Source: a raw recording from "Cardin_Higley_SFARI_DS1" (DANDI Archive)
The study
Widefield calcium imaging of the neocortex in awake, head-fixed mice, comparing large-scale activity in control, MeCP2 knock-down and MeCP2 overexpression animals. MeCP2 regulates gene expression; its loss causes Rett syndrome and its excess MECP2 duplication syndrome.

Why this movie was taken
One of many recordings, not chosen for what it shows; it may be uneventful. Control male mouse 104; no stimulus listed. Dorsal neocortex, both hemispheres from above. GCaMP (470 nm excitation) brightens with neural activity pooled over many cells per pixel; the authors corrected for blood flow. Left: fluorescence, fixed contrast. Right: dF/F against each pixel's clip mean, smoothed, -3.8% (black) to +4.9% (white), so grey levels are relative to this clip only. Changes along the midline and rear veins are likely residual blood signal; mottling is noise. 200 frames, 0 to 59.7 s, about 0.3 s each (3 raw frames averaged); image lines subsampled and enlarged. No motion or bleaching correction by the preparers. Scale not recorded; view may be rotated or mirrored. Wheel running (2 s means): mainly about 12-16, 26-28, 34-38, 44-48 and 52-60 s, otherwise near zero. Face movement was highest at 24-26 s, and also high around 12-16, 34-38 and 44-48 s.

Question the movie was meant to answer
How does activity across the dorsal cortex vary over time and between regions and hemispheres, and does it relate to running or face movement?

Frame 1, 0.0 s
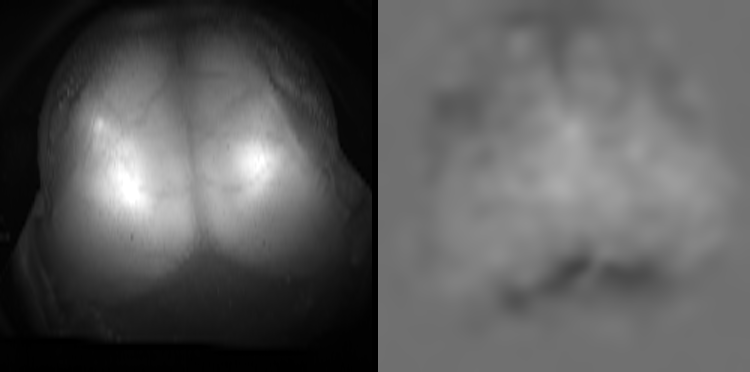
The two hemispheres of an awake mouse's dorsal neocortex lie on either side of the midline sinus, with frontal and motor areas toward the nose, somatosensory cortex lateral to them, retrosplenial cortex along the posterior midline and visual areas at the back. When neurons fire, calcium enters through voltage-gated channels and synaptic receptors and binds GCaMP, so each pixel pools the recent activity of many cell bodies and neurites, weighted toward the upper layers. Callosal axons and shared thalamic input usually keep matching areas of the two sides in step. In other work, locomotion and facial movement accompany arousal, when acetylcholine and noradrenaline release shifts cortical state. This control animal, with normal MeCP2, lets us ask how such fluctuations track its spontaneous running and face movements.

At the start the mouse is not running, and its cortex is only modestly above its clip average, most clearly in medial and central areas of both hemispheres, with no sharply active region. The strong patches in raw fluorescence probably reflect indicator level and illumination rather than firing, since dF/F shows no matching hotspots. The low band along the posterior margin follows the large veins and is probably residual blood signal, not neuronal silence.

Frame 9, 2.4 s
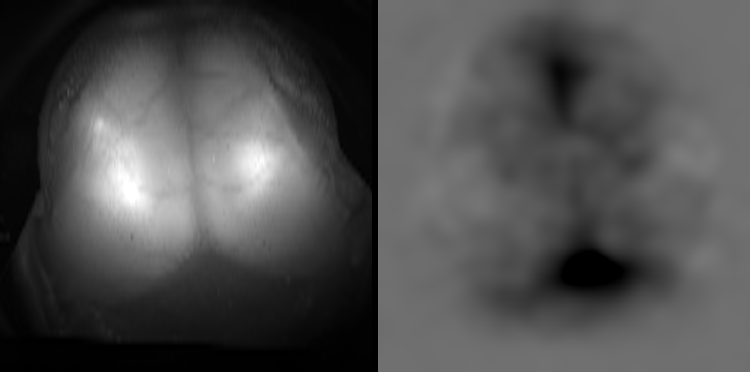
Medial cortex quiets in both hemispheres while the mouse stands still, going from about 1% above its clip average to more than 1% below it by 2.1 to 2.4 s. Frontal cortex starts near average and falls less, whereas lateral, probably somatosensory, areas stay near or just above average. The similar fall on both sides suggests a shared influence, perhaps less recurrent and thalamic drive during a lull in arousal. The hemispheres do not stay perfectly matched: lateral cortex is modestly raised on both sides at 0.3 s, then one side stays raised by about 1% from 0.6 to 1.2 s while the other has faded. A rise lasting several frames is more than flicker, so it may be a brief local burst.

The strongest change lies over the frontal midline and the rear venous confluence, where the signal dips, recovers by 0.9 s and then deepens again from 1.2 s. Blood volume in the sinuses probably swells and absorbs more light than the correction removes. Because neighbouring medial cortex darkens alongside, part of its apparent quieting may also be vascular.

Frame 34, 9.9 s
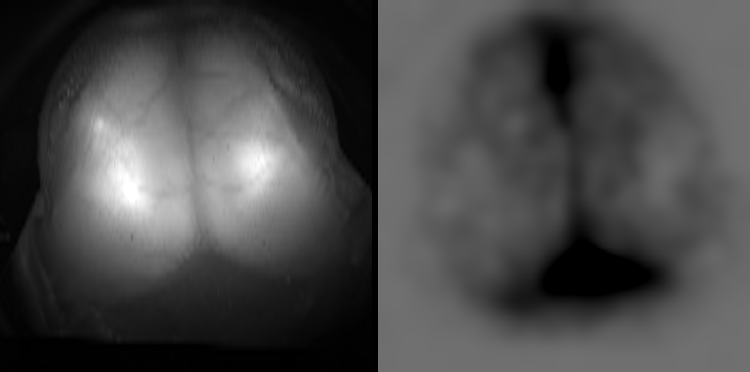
The cortex stays in a low-activity state while the mouse stands still, and the level swings up and down in both hemispheres together. Medial and central areas sink to about 2% below their clip average by 3.6 to 4.8 s, partly recover at 7.2 to 7.8 s, sink again at 8.7 s and are only slightly higher at 9.9 s. Lateral, probably somatosensory, cortex stays nearer average. Anterolateral frontal cortex swings on its own: it rises to about average at 5.1 s, then at 6.0 s falls to about 2.4% below on both sides while the areas behind it have already begun to recover.

Running cannot explain these swings, since the wheel is still. The main recovery does fall in the 6-8 s window, when average face movement roughly doubles, so small shifts in arousal or facial movement may supply the shared drive, with callosal axons helping to keep the sides aligned. One coincidence at this time resolution is weak evidence.

The midline sinus and rear veins darken and widen with the first dip, then narrow as cortex recovers. This parallel makes a residual blood-volume contribution likely, so not all of the fall can be read as reduced firing.

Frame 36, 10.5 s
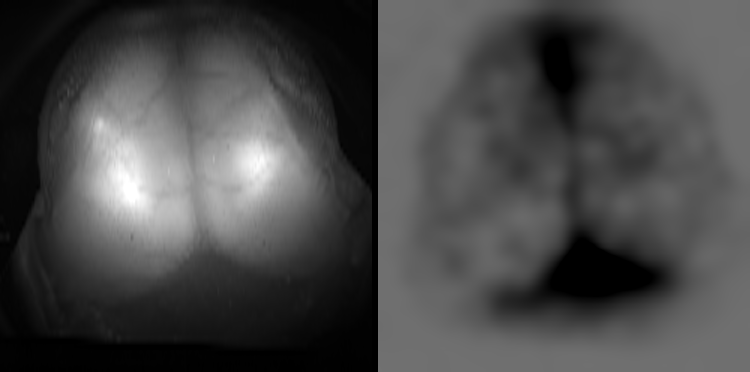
Posterior cortex continues the partial recovery that began at 9.9 s. Posterior areas, probably visual and retrosplenial cortex, rise from more than 1% below their clip average to within about 0.5 to 1% of it in one hemisphere, and less in the other. Central areas, probably medial somatosensory and motor cortex, stay about 1.7% low on both sides at 10.5 s. The rise is therefore regional, perhaps because thalamic or recurrent input returns to posterior networks first. The change is small, and the finer patches shift within 0.3 s, so they are probably noise rather than separate local bursts.

The large rear veins and the frontal midline sinus stay strongly dark while nearby posterior cortex brightens. A simple draining of those vessels therefore does not explain the rise, although residual blood signal in smaller vessels could contribute. Face movement is already raised in the 10-12 s average and the wheel turns slightly, so the mouse may be leaving rest, but whether movement had begun by 10.5 s cannot be told.

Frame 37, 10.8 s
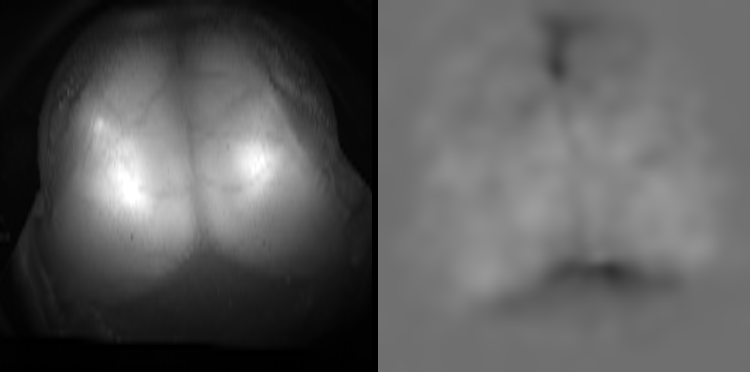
Much of the dorsal cortex leaves its low state almost at once, rising in both hemispheres from a little over 1% below its clip average to 0.5 to 1% above it within 0.3 s. Posteromedial, central and lateral areas lift together, while anterior frontal cortex reaches only about average. Central cortex has now caught up, so any posterior lead at 10.5 s was very brief. Such a fast bilateral rise fits a burst of shared thalamic or neuromodulatory drive, with callosal axons helping to align the sides. It falls in the 10-12 s window, when face movement is already raised and the wheel has barely moved, so facial movement or arousal is a likelier partner than running. In other work, cortical activation ramps up before spontaneous locomotion (PMC10120783), but 2 s behaviour averages cannot fix the order here.

The frontal midline sinus and rear veins lose most of their darkness in the same step, although the vessels do not shift sideways. That is abrupt for venous draining alone; imperfect blood correction, or light from active cortex scattering over the dim veins, could contribute. The first of these would inflate the apparent neuronal rise too.

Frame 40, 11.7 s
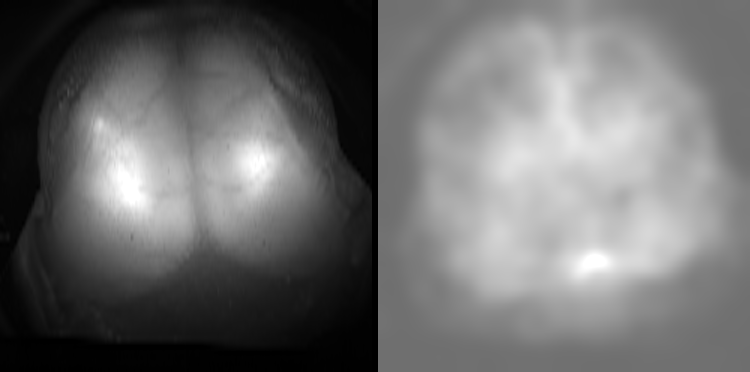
Almost the whole dorsal cortex jumps into a high state at 11.7 s. From 10.8 to 11.4 s, central and posterior cortex holds the roughly 1% rise of the previous step, while anterior frontal cortex slips back below average at 11.1 s. Within the next 0.3 s most areas of both hemispheres reach 2 to 3.5%, strongest in central cortex, probably medial motor and somatosensory areas, and in posterolateral, probably visual, areas. Anterolateral frontal cortex rises less on both sides.

So broad and symmetrical a step fits shared thalamic or neuromodulatory drive, perhaps with the transition into the running and face movement of about 12-16 s, though the 2 s averages cannot show which came first.

The frontal midline sinus and rear venous confluence flip from dark to bright in the same step. The confluence exceeds cortex only as a percentage, because it is dim; its gain in light is less than half that of central cortex. Scattered cortical light could supply part of it. In mice carrying inert GFP, vessel changes at locomotion onset alone raise apparent fluorescence by about 1% (PMC12119086), so residual blood signal may still enlarge the cortical rise.

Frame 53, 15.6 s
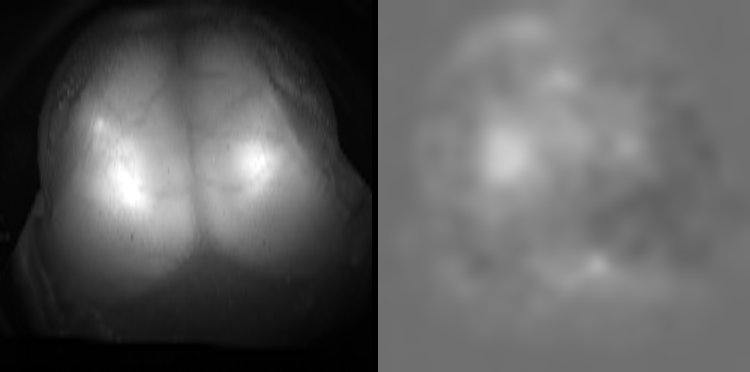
The cortex reaches its highest level so far as the running and face-movement bout begins, then falls back before the reported bout ends. At 12.3 s both hemispheres are strongly raised, most of all in paired central patches, probably limb somatosensory and motor cortex, where movement commands and feedback from the limbs could add to arousal drive. In other work somatosensory areas are the most active during steady walking (PMC10120783). These patches also hold some of the strongest indicator signal, which could enlarge their swings. By 13.8 s posterior cortex has dropped well below its peak while the central patches stay higher.

The two sides do not stay matched. One patch leads slightly at 12.3 s and the other at 13.8 s. By 15.0 s both have sunk to about 2%, close to the rest of cortex, but at 15.3 s the first fires again alone, to more than 3.5%, and is still about 3% up at 15.6 s, while its partner eases and posterolateral cortex opposite goes slightly below average. This is a fresh one-sided burst; uneven limb use might explain it, but limbs are not recorded.

At 12.9 s the rear confluence fades while cortex stays high, and at 14.4 s it flares without a matching cortical peak. This supports a real neuronal component, although residual blood signal probably contributes along the midline.

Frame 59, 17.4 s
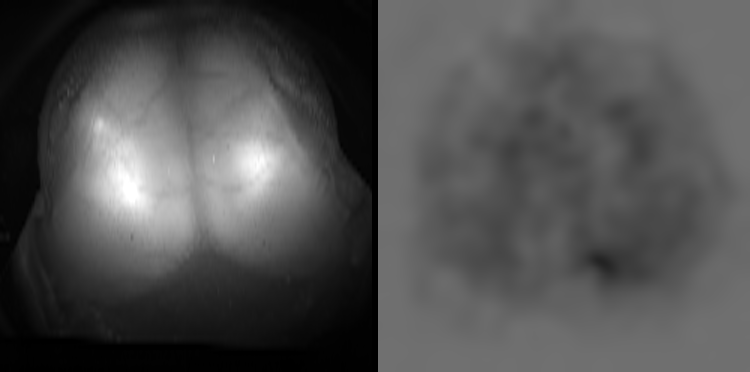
The cortex drops out of its movement-related high state as running ends and face movement declines, going from near or above its clip average to about 1% below it in both hemispheres by 17.1 to 17.4 s. The regions do not fall together. The one-sided central patch, probably limb somatosensory or motor cortex, sinks from about 3% at 15.6 s to about 1.5% at 16.2 s, when its partner is no lower, so the central asymmetry has gone. Posterolateral, probably visual, cortex opposite the earlier burst then rises from just below average to about 2% above at 16.5 s, and is largely gone by 16.8 s while frontal and lateral areas are already sinking. This one-sided burst could reflect visual input or an eye movement, neither of which is recorded.

The later bilateral fall fits withdrawal of shared arousal drive and movement feedback, as calcium is pumped out and GCaMP dims. The rear confluence flares at 15.9 to 16.2 s and turns dark by 17.4 s. Blood inflow lagging the earlier activity, if undercorrected, could therefore deepen the trough.

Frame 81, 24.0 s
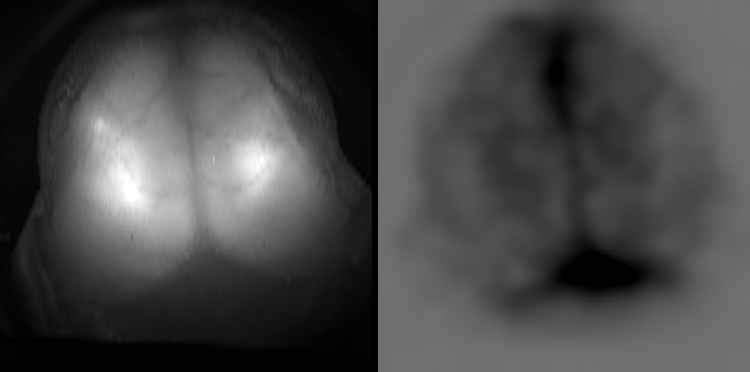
The cortex sinks well below its level during the run, then swings bilaterally while the mouse stands still. Both hemispheres reach about 2% below their clip average by 18.0 s, stay low to 19.8 s, return close to average at 20.4 s, slip by about 1% and drop again from 22.8 s, lowest at 23.7 s. Paired central patches, probably limb somatosensory and motor cortex, are lowest at 18.6 and 22.8 s, and one stays about 1.4% low at 20.4 s when most areas have recovered. Similar territory was most raised during running, so lost movement commands and limb feedback may add to the withdrawal of arousal drive. In other work cortex stayed active as spontaneous walks stopped (PMC10120783), so this undershoot needs some further cause.

The 20-22 s recovery falls in a window of slightly more face movement, which would suit a small rise in arousal. The frontal midline sinus and rear confluence darken in both troughs and largely clear at 20.4 s, so residual blood volume probably deepens these swings. By 24.0 s, however, cortex has partly lifted while those vessels stay dark, a separation also seen at 10.5 s. No broad activation accompanies the start of the 24-26 s face-movement window yet.

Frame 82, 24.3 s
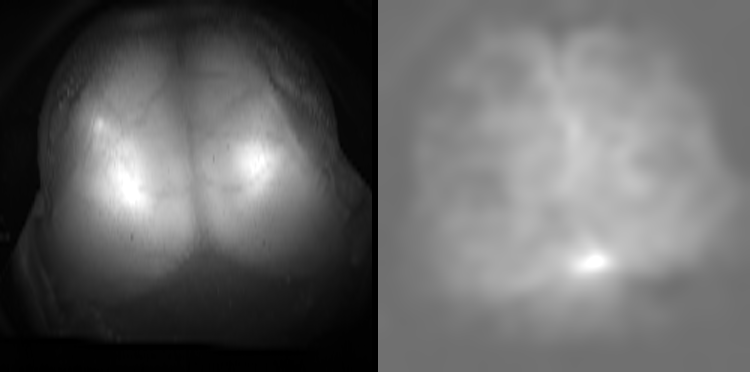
Nearly the whole dorsal cortex switches from its post-run low to a high state within 0.3 s, going from about 1.5% below its clip average to roughly 1 to 2% above it in both hemispheres, the largest single step so far. The switch falls in the 24-26 s window, when face movement is at its highest but the wheel is still near zero, so running is not needed for it. A shared arousal signal linked to facial movement is a likely driver; in other work acetylcholine and noradrenaline axons across dorsal cortex carry a common signal that rises with whisking (PMC10238096). The 2 s averages cannot show which came first.

The pattern is more even than during running at 12.3 s. Medial and central cortex is slightly highest, but no strong paired central patches stand out in this first frame.

As at 11.7 s, the rear confluence flips from dark to bright and the frontal midline loses its darkness. The vessels do not shift sideways, and the dim confluence gains less light than bright central cortex, so a sideways brain shift is not the cause. Shared residual blood signal could still inflate the step.

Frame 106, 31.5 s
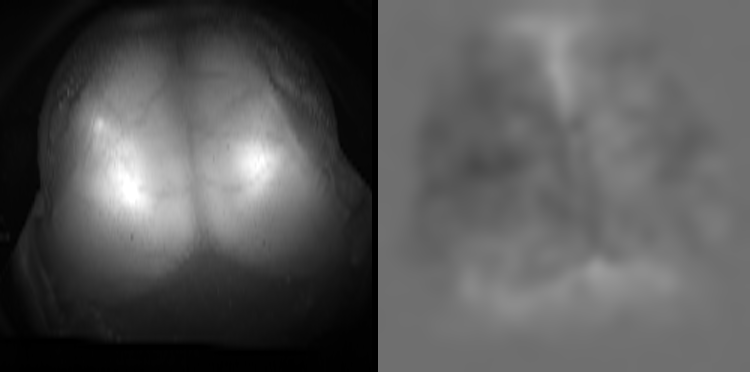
The cortex stays high from the face-movement window into the 26-28 s run, then falls in steps with a rebound. Paired central patches, probably limb somatosensory and motor cortex, emerge by 24.6 s and reach about 4% above average on both sides at 24.9 to 25.2 s, while the wheel average is still near zero. Limb preparation or small limb movements may therefore already recruit them. The broad peak comes at 26.4 s, when central and retrosplenial cortex reach about 4% while lateral and frontal areas rise less.

By 27.9 s most cortex is near or slightly below average, yet both patches remain about 1% up, as if limb-related drive outlasts the shared signal. Cortex lifts briefly at 28.2 s, fades, then jumps by about 1.5% on both sides at 29.7 s and stays near 1.7% at 30.0 s. The wheel has stopped by then but face movement remains fairly high, so facial arousal may drive this rebound. It is gone by 30.3 s, and cortex sinks below average in one hemisphere by 31.5 s.

The rear veins and frontal midline surge at 26.7 s, so residual blood signal probably inflates that peak. They stay bright through the dips that follow, unlike in earlier troughs, so reduced firing probably contributes to these falls.

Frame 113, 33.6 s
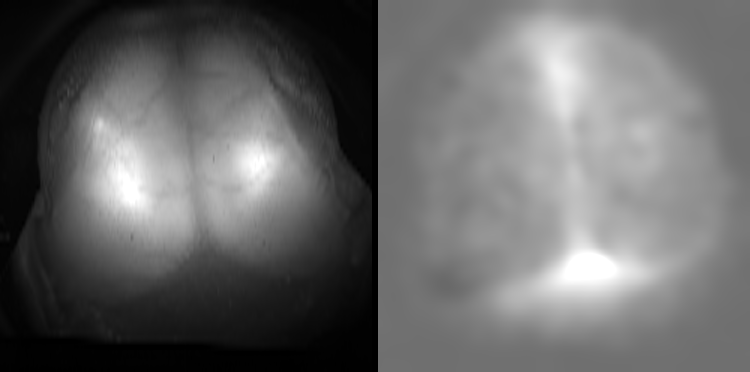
The cortex completes its post-run sink with a focal trough, then climbs back just before the 34-38 s run and face movement. Both hemispheres fall together by 31.8 s, and at 32.1 s paired central patches, probably limb somatosensory and motor cortex, reach 2.5 to 3% below average, deeper than their surroundings. They remain low at 32.4 s while frontal cortex is back to average and lateral cortex is recovering. Similar territory led during running, so limb-related networks swing furthest both ways, perhaps through lost limb feedback or local inhibition, although strong indicator signal there may exaggerate the swings. The frontal midline is not dark and the patches do not follow large veins, so reduced firing is a likely cause.

By 33.0 s the patches are shallow, about 1% below average, and by 33.6 s most cortex is about 1 to 2% above average, one hemisphere higher. Rising arousal or movement preparation could drive this, and the 32-34 s average already contains a little wheel movement. The rear confluence flares far above cortex in percentage terms, so residual blood signal probably inflates the rise.

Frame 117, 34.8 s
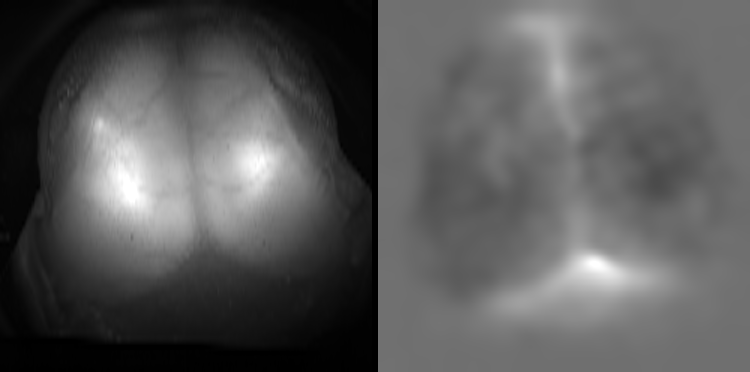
The cortex loses its brief high state and slips to about its clip average, although the 34-38 s running and face-movement window has opened. Activity peaks near 2% at 33.9 s, eases to 1.4% at 34.2 s and 0.6% at 34.5 s, and by 34.8 s most of cortex is just below average in both hemispheres. Lateral central cortex, probably somatosensory, goes lowest, about 1% below on each side, with its deepest point in the hemisphere that was higher at 33.6 s, while medial posterior cortex on that same side stays slightly raised. Shared thalamic or neuromodulatory drive probably lapses as calcium is cleared, with local inhibition perhaps deepening the lateral troughs.

The earlier suggestion of a sustained rise into movement is therefore weakened; the rise may have accompanied movement onset only, running may start and stop within the 2 s average, or the cortex may not follow it steadily. The rear confluence and frontal midline fade alongside, so residual blood signal may contribute, but they remain bright while cortex falls, which supports some real loss of firing.

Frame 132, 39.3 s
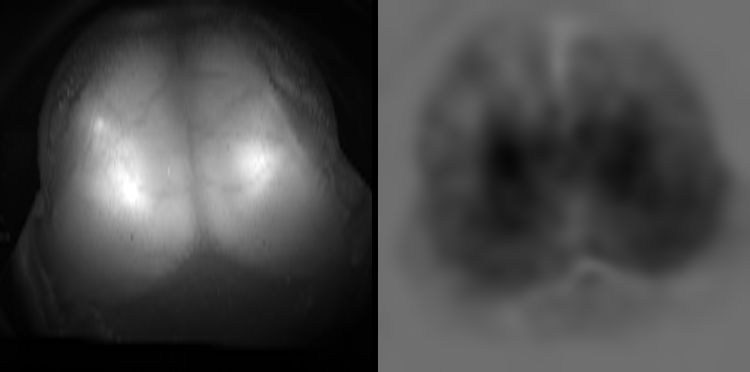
The cortex passes through the 34-38 s run without a sustained high state, and its central patches then fall into their deepest trough so far as the bout ends. At 35.4 s frontal cortex on both sides and posterior, probably visual and retrosplenial, cortex on one side rise, while central areas stay slightly below average. At 36.9 to 37.2 s most areas are raised by about 1%, and one central patch fires alone to about 2.5%. This is the patch that burst one-sidedly at 15.3 s, again late in a run, and it is gone within 0.6 s.

Running and face movement therefore do not reliably recruit the paired patches, which weakens a simple limb-drive account; gait, posture or the state before the run may matter. Yet these areas, probably limb somatosensory and motor cortex, lead the fall at 38.1 to 38.4 s, while frontal cortex is at or above average, and reach 3% or more below average at 39.3 s. Loss of limb feedback and arousal drive, perhaps with local inhibition, could explain this.

The rear veins fade alongside but never turn strongly dark, so reduced firing probably contributes, though blood changes within cortex could deepen the trough.

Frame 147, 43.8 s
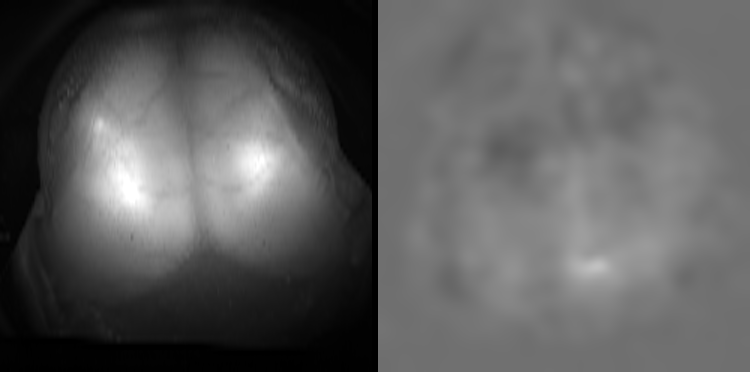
The cortex holds its post-run low state for about four seconds while the mouse stands still, then leaves it over about a second just before the 44-48 s running and face-movement window. Both hemispheres stay about 2% below their clip average from 39.3 to 42.9 s, and the paired central patches, probably limb somatosensory and motor cortex, remain lowest at 3 to 3.5% below. Sustained loss of arousal drive and limb feedback could keep these networks quiet; face movement is also low through most of this rest. Anterolateral frontal cortex stays nearer average.

The recovery begins at 43.2 s and quickens, so that by 43.8 s most areas are near average and posterior cortex about 1% above, while the central patches lag, more clearly on one side. Rising arousal before movement is a plausible driver, but limb-related cortex does not lead this time.

The rear veins darken gradually from 39.6 s and strongly only by 40.8 s, after the cortex is already low, which supports reduced firing at the onset; blood volume may deepen the later trough. They turn bright with the recovery, so residual blood signal may inflate that rise.

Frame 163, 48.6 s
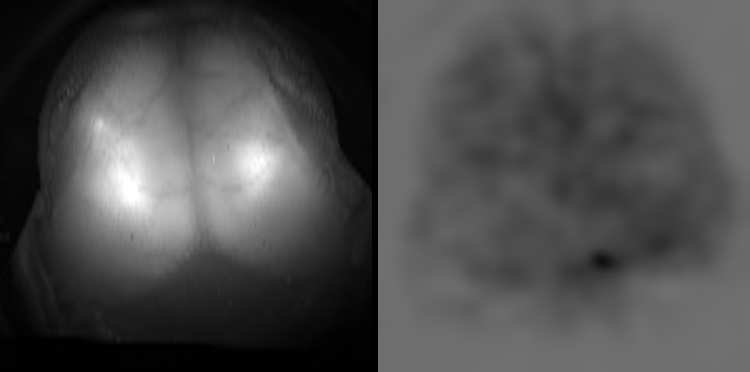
The cortex rises only modestly during the 44-48 s run and face movement, although this is the fastest running so far, then drops across both hemispheres as the bout ends. Most areas first reach about 1 to 2% above their clip average at 44.1 s, ease, and climb again to a similar level at 46.2 to 46.5 s, with central and retrosplenial cortex about 2% up. Lateral zones, probably somatosensory cortex, stay nearer average, so shared arousal drive does not reach all areas equally or is partly offset by local inhibition. Cortical level does not scale with running speed.

One central patch, probably limb somatosensory and motor cortex, lagged at 43.8 s but outlasts the rest at the end: it is still about 1% up at 47.7 and 48.0 s, when most cortex has returned to average and its partner has faded. Limb-related activity on one side may outlast the shared drive.

By 48.6 s both hemispheres lie 1 to 1.5% below average, without the deep paired patches of earlier troughs. The rear veins and midline peak at 46.2 to 46.5 s, then the confluence turns dark, so residual blood signal probably inflates both the rise and the fall. The persistent patch, away from large veins, is the better evidence of firing.

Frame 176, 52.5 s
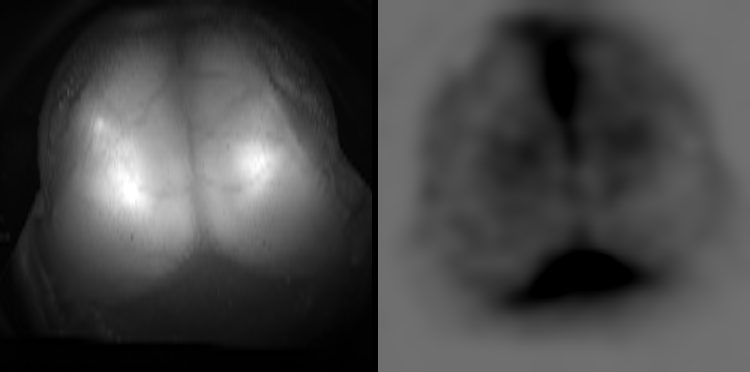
The cortex sinks into another rest-period trough after the 44-48 s run, interrupted by two brief recoveries, and is only lifting slightly as the 52-60 s run opens. Both hemispheres return to about their clip average at 49.2 to 49.5 s; the rear confluence and lateral rims brighten only at 49.2 s, so blood signal or slight movement out of focus may inflate that frame. Activity then falls to about 2% below average by 51.0 to 51.3 s, rebounds to about 1% below at 51.6 s, and drops again to the deepest whole-cortex level so far, about 2.3% below, at 52.2 s. By 52.5 s it has lifted a little, most in lateral and posterior cortex.

The paired central patches, probably limb somatosensory and motor cortex, reappear as low areas from 49.8 s and remain lowest at 52.5 s. Loss of limb feedback and arousal drive could again quiet them most, and the opening of the running window has not yet visibly re-engaged them.

The frontal midline sinus and rear veins darken and widen with each fall and narrow at 51.6 and 52.5 s. Residual blood volume therefore probably deepens this broad trough more than the one at 39.3 s; the patches, set apart from the large veins, are better evidence of reduced firing.

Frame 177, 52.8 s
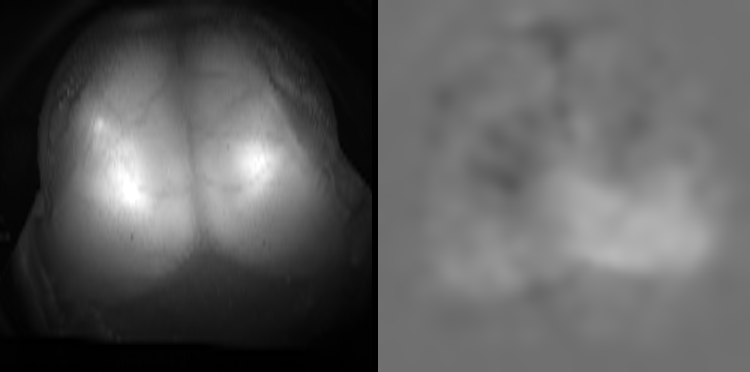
Posterior cortex switches on within 0.3 s, early in the 52-60 s run and mostly in one hemisphere. Retrosplenial and visual areas there, probably, rise together from about 1.5% below their clip average to about 2% above it, while the matching areas opposite reach only about 1%. Frontal cortex merely returns to average, and the paired central patches, probably limb somatosensory and motor cortex, remain at or slightly below it. Limb-related networks therefore do not lead this activation.

Shared arousal drive with running could lift both sides, while stronger visual or thalamic input to one hemisphere might add the asymmetry; the one-sided posterior bursts at 16.5 and 35.4 s were in the same hemisphere, but gaze is not recorded.

The rear confluence and frontal midline lose their strong darkness in the same step, so residual blood signal may inflate the general rise. Unlike at 24.3 s, the confluence stops only about 1% above average instead of flaring, below the active posterior cortex, and the vessels do not shift sideways. This makes the regional posterior excess good evidence of firing.

